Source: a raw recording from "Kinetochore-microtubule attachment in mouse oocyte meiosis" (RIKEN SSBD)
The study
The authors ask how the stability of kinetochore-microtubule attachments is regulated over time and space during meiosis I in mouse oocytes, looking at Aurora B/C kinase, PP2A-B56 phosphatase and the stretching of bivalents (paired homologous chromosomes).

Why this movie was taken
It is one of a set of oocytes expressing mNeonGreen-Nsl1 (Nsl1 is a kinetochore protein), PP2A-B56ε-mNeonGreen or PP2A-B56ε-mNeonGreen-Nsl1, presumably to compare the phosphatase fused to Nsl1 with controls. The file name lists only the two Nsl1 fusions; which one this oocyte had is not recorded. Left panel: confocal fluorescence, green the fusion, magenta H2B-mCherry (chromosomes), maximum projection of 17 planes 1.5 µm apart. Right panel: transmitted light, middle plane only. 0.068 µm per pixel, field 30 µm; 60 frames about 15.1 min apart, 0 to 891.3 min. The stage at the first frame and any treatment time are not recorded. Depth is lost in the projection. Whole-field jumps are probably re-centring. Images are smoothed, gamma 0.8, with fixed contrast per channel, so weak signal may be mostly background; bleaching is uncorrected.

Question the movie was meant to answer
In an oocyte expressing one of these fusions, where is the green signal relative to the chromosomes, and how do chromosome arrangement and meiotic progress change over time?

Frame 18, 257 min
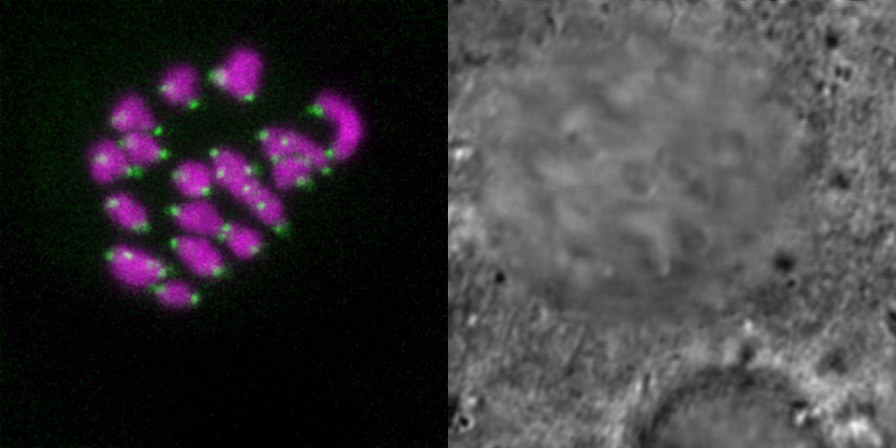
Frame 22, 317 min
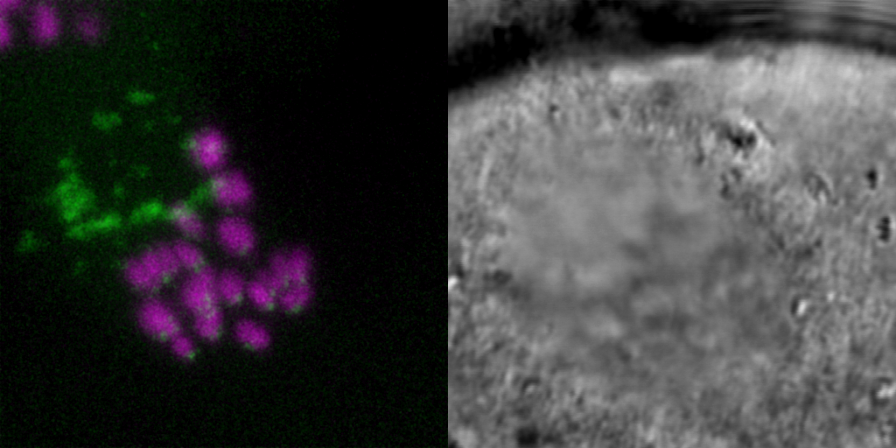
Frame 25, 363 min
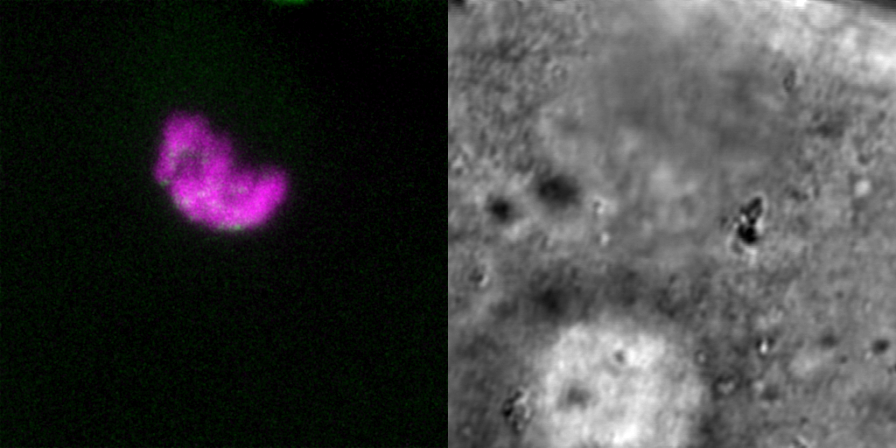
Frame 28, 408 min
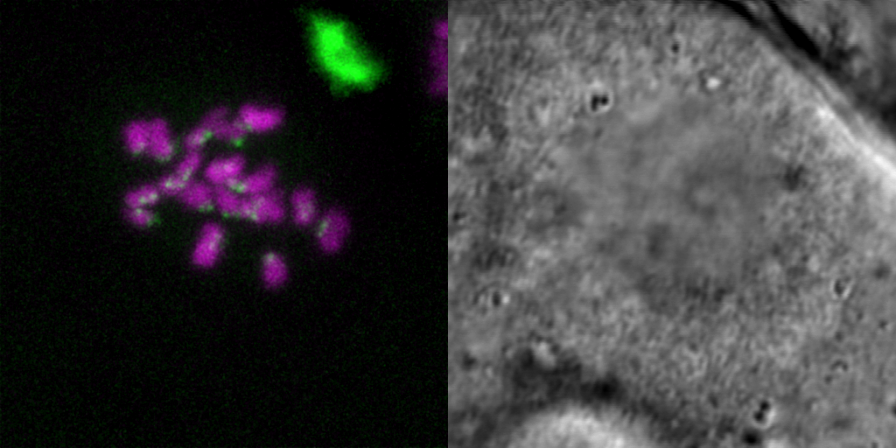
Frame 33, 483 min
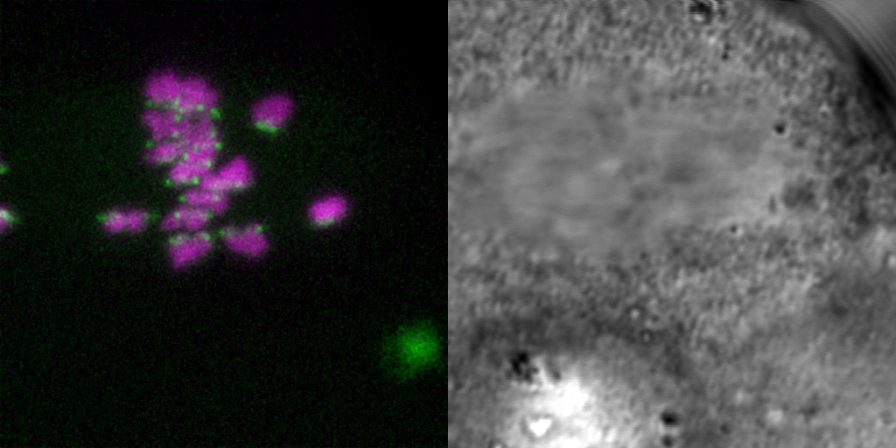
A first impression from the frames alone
The kinetochore fusion moves onto the anaphase midzone and forms an intense midbody. Seen: at 317 min irregular fusion bands appear between the separating sets while kinetochore foci on the retained set dim by about half. By 332-347 min the bands have become one compact, very bright cortical mass, still intense at 408-423 min, with a weaker rounder patch at 483 min. Known: Nsl1 is a Mis12-complex kinetochore subunit and is not expected there, whereas PP2A-B56 can be redirected to the central spindle in anaphase. Inference: the B56 part may override the Nsl1 tether, so this would be a phosphatase-carrying fusion that partly leaves kinetochores at anaphase. If so, the tether does not restrict phosphatase to kinetochores, which matters when interpreting any effect on attachment. Aggregation or overexpression of an Nsl1 fusion could also produce it.

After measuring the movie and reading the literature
Kinetochore probe also builds up at midbody
When this mouse egg cell divides, a fluorescent fusion that marks the chromosomes' microtubule-attachment sites also gathers between the separating chromosomes and at the cut site beside the small polar body, in 3 of 4 cells filmed, but which fusion each cell carried is not recorded.

Untested first: the fusion in this oocyte is not recorded, and no file here can settle it. The only presumed Nsl1-only oocyte has an unfavourable view. Everything about B56 below is inference.

What is seen is clear. In anaphase I, green bars lie between the two chromosome sets (317 min) and by 332 min form one dense mass at the division site beside the polar body. It is bright at 408-423 min and nearly gone by 499 min. This is the behaviour of a midzone becoming a midbody. Three of four oocytes show it: L24, L12 and L16. L1 does not, but it divides nearly end-on and one chromosome set leaves the stack. Projection could hide L1's midzone; it is unlikely to have created the other three.

The first reader proposed that the fusion leaves kinetochores for the midzone. Kinetochore foci do dim, starting before anaphase. L1 foci dim too, though less steeply (47% in 30 min against 63% in 15 min). At 332 min the midbody holds at least 4.4 times the peak kinetochore pool, so foci cannot be its main source. At 317 min, however, the midzone is only about as large as that pool, so a partial transfer is possible. Chromosome-wide green also falls and the background does not measurably fall, so I cannot name the main source.

The four movies show three patterns. L1 has kinetochore foci in the intact nucleus and little arm signal in meiosis I. L12 and L16 have a dark nucleus, weak kinetochores and arm signal rising before anaphase. L24 combines nuclear-stage foci with rising arms and the midbody. I infer Nsl1 alone, B56ε alone and B56ε-Nsl1. File names list only the Nsl1 fusions, which argues against part of this. Plain Nsl1 in L24 remains about one in four.

If the inference holds, this is mostly expected. B56 phosphatase works at the central spindle in mitotic cells, and the nearest opened result places worm oocyte B56 on the anaphase I central spindle (PMC7787666). What would be new is mouse B56ε at the midbody despite an Nsl1 tether, from one oocyte. It matters little for attachment experiments, as the midzone pool appears only at anaphase. The pre-anaphase arm signal is more relevant but modest (arm/red 0.107 at most in L24).

The source paper could not be opened, and may itself show this.

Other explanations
1. L24 is plain mNeonGreen-Nsl1, and excess Nsl1/Mis12 complex binds midzone microtubules (about 0.25). For: GV foci and strong kinetochores like L1; MIS12 reported to bind beta-tubulin (PMC13336412, search abstract only). Against: not seen in L1 (imperfect view); arms resemble L12/L16.
2. L12, L16 and L24 are all B56ε-Nsl1 at different levels (about 0.12): the two-construct reading of the file name. L24's construct is then the same as in the best explanation.
3. Aggregation, debris or autofluorescence (about 0.03). Against: ordered bars in early anaphase, compaction and fading, in 3 of 4 oocytes.
4. Generic trapping of mNeonGreen in the bridge (about 0.03). Against: bars form before the bridge; not seen in L1.
Separate sub-claim, 'the midbody is built mainly from protein leaving kinetochores': about 0.1, as the foci held at most about a quarter of the midbody amount. A partial contribution is open, given the steeper dimming in L24.

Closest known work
NEAREST OPENED: PMC7787666 (passages read). In C. elegans oocyte meiosis I, the PP2A scaffold and B56 orthologues PPTR-1/2 are on the central spindle in anaphase I, PPTR-2 also on chromosomes. Same stage and phosphatase. Left as new, if the construct inference holds: mouse, the B56ε isoform, persistence in a midbody, and that an Nsl1 fusion does not prevent it.
Bastos 2014 JCB (PMC4274259; could not be opened): KIF4A and PP2A-B56 at the anaphase central spindle; known here by title and through PMC7108865 (passages read) and PMC12357305 (passages read; proposes B56 redirection to KIF4A in anaphase).
PMC5586252 (passages read): B' (B56) binds phosphorylated Cyk4/RacGAP1 and other midbody ligands, human.
PMC7253481 (passages read): Prc1 accumulates at the anaphase I midzone after being on kinetochores in mouse oocytes; different protein.
PMC7072534 (passages read): mouse oocyte B56 review; my word search returned no midzone or midbody text.
PMC10979585 (search abstract only): KIFC3, centromere to midbody in mouse oocytes.

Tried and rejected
Spliced or repeated frames: none. Automated off-chromosome blobs at main frames 30-34 were chromosomes (high red) and were discarded; frame 33 uses a check. Plain peak counts included noise, so aperture sums were used; that detection at f22 (45 foci) may include midzone fragments. Chromosome counting in L1 failed to separate bodies. First script failed.
PROJECTION: a maximum projection cannot create a bar or mass, but could superpose signal from another depth. In 3 oocytes at different orientations the signal lies between the sets, so chance overlay is unlikely. Projection undercounts thick objects more than point foci, and saturation lowers the midbody sum, so the amount ratio is conservative in those respects; the fixed contrast and gamma make it approximate. The imaged depth could, however, produce L1's absence. L12/L16 show red at about a quarter of green in the midbody, perhaps green bleed or display clipping. Expression cannot be compared between movies.
WITHDRAWN from the first version: that most midbody protein must come from cytoplasm, and that L1 dims to the same degree.

